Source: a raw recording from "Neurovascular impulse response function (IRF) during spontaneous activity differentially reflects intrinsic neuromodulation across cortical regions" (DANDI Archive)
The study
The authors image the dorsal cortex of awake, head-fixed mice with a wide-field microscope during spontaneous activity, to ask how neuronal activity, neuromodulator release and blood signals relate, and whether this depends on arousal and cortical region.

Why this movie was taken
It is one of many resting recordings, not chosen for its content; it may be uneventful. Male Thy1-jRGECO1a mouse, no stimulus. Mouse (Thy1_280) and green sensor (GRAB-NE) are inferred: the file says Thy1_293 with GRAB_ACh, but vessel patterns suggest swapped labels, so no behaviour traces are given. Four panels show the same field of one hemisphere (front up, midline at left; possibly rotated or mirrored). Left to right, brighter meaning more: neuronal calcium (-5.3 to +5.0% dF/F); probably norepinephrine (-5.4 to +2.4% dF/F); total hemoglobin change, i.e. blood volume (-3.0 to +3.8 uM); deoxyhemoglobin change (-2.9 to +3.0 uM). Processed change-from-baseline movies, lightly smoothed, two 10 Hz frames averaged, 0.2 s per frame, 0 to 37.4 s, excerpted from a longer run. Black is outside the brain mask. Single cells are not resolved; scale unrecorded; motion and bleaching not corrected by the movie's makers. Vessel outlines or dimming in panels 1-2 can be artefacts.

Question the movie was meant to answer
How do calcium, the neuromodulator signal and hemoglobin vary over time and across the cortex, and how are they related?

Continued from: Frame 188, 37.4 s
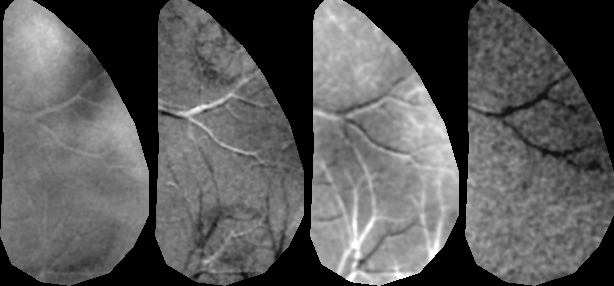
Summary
Active cortical neurons draw in oxygenated blood by dilating arterioles, and veins carry the fresher blood toward the midline sinus. In this resting mouse, regional firing lasted fractions of a second while blood changed over seconds. Calcium bursts and wide surges (4.8, 6.8, 12.2-12.4, 30.2 s) often ended in abrupt silence, probably down-states; in other studies local neuronal silences of this kind mark drowsiness [PMC4686423]. This alternation weakened to less than half its usual size from about 18 to 21 s, after a deep silence and brain motion, as if the mouse were briefly more aroused. Blood volume filled (about 5.6, 13.0, 18.4-19.6, 26.0, 31.0 and 37.4 s) and emptied with a tendency to repeat every 6-7 s, within the vasomotion range of 0.05-0.25 Hz [PMC12361817]. Deoxyhemoglobin moved opposite to blood volume about 0.4 s later, as expected if flow changed faster than oxygen use. The clearest local sequences were frontal: firing at 9.8-10.6, 29.4-29.6 and 33.4-33.8 s, each followed by filling there within about a second. The norepinephrine signal ran opposite to blood volume throughout.

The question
The movie answers much of it by correlation. Calcium varied fastest and most regionally; blood volume, deoxyhemoglobin and the norepinephrine signal were each shared across regions about twice as strongly. Blood volume trailed local calcium by 0.6-1.0 s with moderate correlation (mean 0.41, against at most 0.16 with calcium shifted in time), stronger in central and medial cortex (0.5-0.6) than in frontal and posterolateral cortex (about 0.3). Coupling was graded: the strongest lateral burst (24.6 s, followed by a central surge) preceded a large filling, the weaker 26.8 s burst a small one, and the 20.0-20.2 s posterolateral burst none that could be seen. The unexplained part is probably shared; in other work a global hemodynamic component tracks pupil diameter [PMC4922613]. The norepinephrine signal mirrored blood volume (-0.76 at once, -0.82 when it trails by 0.2 s) and never clearly led it. After subtracting hemoglobin, only flicker near 0.5% remained, so residual absorption, which dims green sensors as hemoglobin rises [PMC11177117], explains it best; slow release hidden beneath, or constriction by norepinephrine, is not excluded. Without behaviour traces, arousal dependence cannot be answered.

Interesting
1. Neuronal silence travelled from medial to lateral cortex at 33.6-34.0 s. It could be a down-state wave in quiet or drowsy wakefulness. Confidence is fairly high for the movement, low for the mechanism; phase-flow analysis with electrode recordings would test it.

2. Frontal and far-lateral neurons ignited together at 9.8, 10.6, 15.2, 26.8 and 37.0 s (calcium correlation 0.59, against 0.12 between frontal and central-medial cortex), yet frontal activity outlasted lateral activity at 37.2-37.4 s. Linked motor and sensory areas may share drive but stop locally. Confidence is moderate for the pairing, low for area identity; atlas registration, whisker video and silencing one area would test it.

3. Venous branches often cleared separately: the anterior one alone at 31.0 s, both by 37.4 s, commonly from the lateral end toward the midline, over about 0.1-0.2 s on average. Each may report oxygenation of its own territory: the anterior branch followed frontolateral tissue (0.92), the posterior one central-lateral and far-lateral tissue (0.93). Confidence is fairly high that they are veins, moderate for territory, since motion recurs (18.4, 24.0, 33.2 s). Motion-corrected flow imaging with local optogenetic activation would test it.

4. Several blood losses began as near-uniform steps of about 0.9-1.2 uM within 0.2 s (15.8, 19.8, 26.4, 33.2 s), very fast for arteriolar tone. Movement, a pressure change or an optical effect may contribute; raw reflectance with respiration and motion traces would tell.

